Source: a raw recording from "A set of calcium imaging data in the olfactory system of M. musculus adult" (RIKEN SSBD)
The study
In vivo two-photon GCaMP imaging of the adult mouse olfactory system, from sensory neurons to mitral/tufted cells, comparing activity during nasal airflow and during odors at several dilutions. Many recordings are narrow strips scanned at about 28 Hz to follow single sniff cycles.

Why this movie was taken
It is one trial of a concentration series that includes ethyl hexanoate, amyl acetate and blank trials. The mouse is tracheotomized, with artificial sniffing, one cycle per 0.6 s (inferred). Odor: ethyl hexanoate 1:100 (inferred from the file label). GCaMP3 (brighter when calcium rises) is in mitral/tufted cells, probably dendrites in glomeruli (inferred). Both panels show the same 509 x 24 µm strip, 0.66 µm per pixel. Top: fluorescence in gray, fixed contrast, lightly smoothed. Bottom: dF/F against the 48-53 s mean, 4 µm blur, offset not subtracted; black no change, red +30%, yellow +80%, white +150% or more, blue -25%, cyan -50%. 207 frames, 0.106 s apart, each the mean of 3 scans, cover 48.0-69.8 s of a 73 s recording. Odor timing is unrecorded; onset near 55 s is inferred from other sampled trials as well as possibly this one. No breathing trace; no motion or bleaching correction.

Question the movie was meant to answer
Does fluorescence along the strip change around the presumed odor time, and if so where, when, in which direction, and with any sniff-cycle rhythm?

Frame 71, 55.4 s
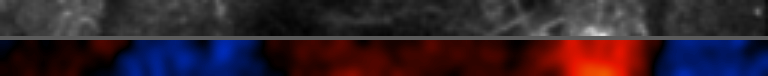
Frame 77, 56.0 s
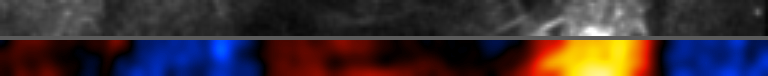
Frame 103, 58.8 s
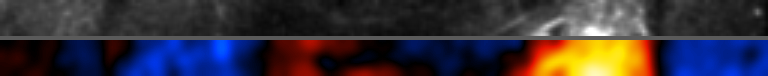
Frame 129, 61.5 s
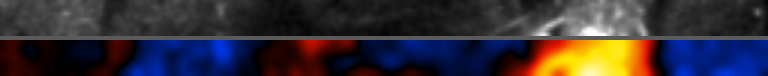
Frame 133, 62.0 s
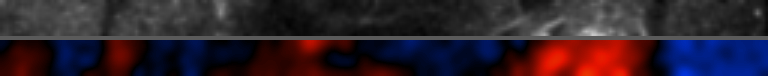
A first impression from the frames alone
During the odor, two glomeruli lose their airflow pulse as well as their resting signal, apparently reaching a floor. Seen: both patches skip the upstroke due at 55.3-55.4 s, then lie nearly flat about 13-17% below the pre-odor mean until about 61.3 s. The second patch's pulse falls from about 7% to 1%, although the leftmost patch still pulses. The flat level is lower than the second patch's ordinary pre-odor troughs (about -5 to -9%). Inference: the pre-odor resting signal probably includes calcium built up by repeated airflow input, and the odor removes it, exposing a floor. That would be gating of mechanosensory input, not simple subtraction from it. The cause could be interglomerular or presynaptic inhibition, or odor blocking the airflow response of the sensory neurons themselves. Per the notes, the second patch keeps its pulse in the blank, while the far-right patch dims there by about half as much.

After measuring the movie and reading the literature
Odor silences airflow rhythm in two unexcited glomeruli
While one odor strongly excites one glomerulus in a mouse's olfactory bulb, two others nearly lose the small calcium beat that follows each puff of air and dim by an amount that losing the beat could largely, but perhaps not wholly, explain.

The cause is untested: sensory axons were not imaged, nothing was blocked, and airflow was never stopped. This is one mouse and one field, with one trial per condition.

Before odor, glomerular tufts brighten and dim once per artificial sniff. When ethyl hexanoate 1:100 arrives, one glomerulus nearly doubles its signal, and in the same 0.1 s frame two others miss their upstroke. The second patch's pulse falls from 7.1% to about 1%, the far-right patch's from 5.7% to near noise. Both settle near -15%, and every odor frame at 56.2-61.2 s is dimmer than the deepest earlier trough. The leftmost patch keeps a beat at about half strength.

Motion, focus and bleaching do not explain it, and averaging three scans or choosing this excerpt cannot remove a beat from two patches alone. In the blank the second patch keeps its pulse, but the far-right patch dims by 6.7% and loses about a quarter of its pulse, so part of its change is not due to odor.

Both patches repeat in the two weaker ethyl hexanoate trials, and the second patch keeps more pulse as odor is diluted: 0.14, 0.25, 0.50. Amyl acetate excites the second patch and instead quiets the far-right patch and the glomerulus that ethyl hexanoate drives. Of 25 patch-movie pairs, 8 dim by more than 9%, and all 8 keep at most half their pulse.

Is the dimming simply the lost rhythm? Largely, perhaps. Level and pulse track each other over 12 separate windows (r=0.90 and 0.75). But the pedestal calculated from pulse size and decay covers only 58-95% of the drop, short in 7 of 7 usable fits. Four of 12 pulse-reduced pairs do not dim at all, and one of six within-trial correlations is absent. After amyl acetate the second patch sinks to -20% with some pulse left, so -15% is not a proven floor. Some tonic loss is plausible. Gating and subtraction with a threshold would look alike.

Sensory-neuron suppression and inhibition within the bulb remain about equal. Grading without change in the visible driven glomerulus hints at the former, but unseen glomeruli, saturation and trial order weaken it.

The nearest paper opened, PMC8059884, shows M/T tufts suppressed by odor, seldom alongside excitatory glutamate input; graded suppression is in PMC11908152, and airflow's share of resting calcium in PMC13116878. The probable source, Iwata 2017, was not available and may show this trial. What is left is a modest measurement: in the patches that dim here, lost beat and lost baseline go together.

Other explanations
1. Suppression at the sensory neurons (odor acting on receptors). About 40%, untested. For: begins in the first odor cycle; P2's suppression grades with dilution (pulse left 0.14, 0.25, 0.50) while the visible driven glomerulus stays at +94, +90, +100%; odor-specific. PMC8059884 finds suppressed M/T calcium seldom coexists with excitatory glutamate input. Against: unseen glomeruli may scale with dose, the driven signal may be saturated, the trials ran in one order.

2. Interglomerular or presynaptic inhibition in the bulb. About 40%, untested. For: onset in the same frame as the driven glomerulus; M/T suppression scales with total excitation (PMC11908152). Against: P1, beside P2, does not dim, so the inhibition must be selective.

3. Weaker airflow or valve transient. Under 5% for P2 (blank pulse 1.22). About 20% as a contributor in P4 (blank -6.7%, pulse 0.72).

4. Motion, focus, bleaching. Under 3% (recovery).

5. Scatter from the driven glomerulus. It cannot dim a patch. It may explain P2's residual pulse, which is in phase with the driven glomerulus (-3, -1, -14 deg). It does not explain P1's retained pulse: that is 9.4 grey units (x1000), against 0.8 in the nearer dark region.

6. Tonic calcium loss on top of the lost pedestal. About 45% as a real contributor, raised by the 7 of 7 shortfalls.

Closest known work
Nearest opened: PMC8059884. Dual glutamate/calcium imaging; suppressed M/T calcium almost never occurs with excitatory glutamate input (2 of 72 anesthetized, 5 of 92 awake), with receptor-level inhibition one suggested cause. Same: odor pushes M/T tuft signal below baseline. Left as new: following the airflow beat and the level together, in one field of one mouse.

PMC11908152 (opened): M/T glomeruli suppressed more at higher concentration (125 of 915 classed as decreasing), odor-specific. Differs: awake; airflow beat not followed in the passages read.

PMC13116878 (opened): basal glomerular calcium falls when a nostril is plugged; mentions 'Inhibited-glomeruli'. Differs: plug, not odor.

PMC6597857 (opened): inhalation-linked M/T suppression, whose detection depends on baseline.

PMC3027679 (opened): rat bulb rhythm depends on nasal airflow.

PMC3610170 (opened): M/T signals modelled as summed sniff responses, for excitation.

PMC7378796 (opened): sniff-locked GCaMP signals.

PMC7335155 (opened): mixture antagonism in sensory neurons.

PMC4219419 (opened): searched terms gave nothing relevant.

Iwata 2017: not opened. Only passages of each paper were read.

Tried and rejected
- One gain scaling pulse and level everywhere: rejected, 4 of 12 pulse-reduced pairs do not dim.
- Lost pulse fully accounting for the drop: not supported, predicted pedestal short in 7 of 7 usable fits. My first, looser estimate spanned the observed drop only by allowing tau up to 0.45 s, above the fitted values.
- Absolute floor: not supported (P2 -19.8% after amyl acetate).
- Motion or focus: rejected. Lost airflow: rejected for P2, not wholly for P4.
- Onset order: same frame in Ehx 1:100, within one frame in the other Ehx trials; uninformative.
- Decay fits starting a cycle early were discarded and redone from the true last peak.
- Residual phase shift of 51-103 deg at 1.65 Hz came largely from a frequency error; at 1.67 Hz P1 shifts 1-22 deg and P2 15-39 deg in Ehx.
- Brightness between trials: not used, baseline differs (P2 0.147-0.261).

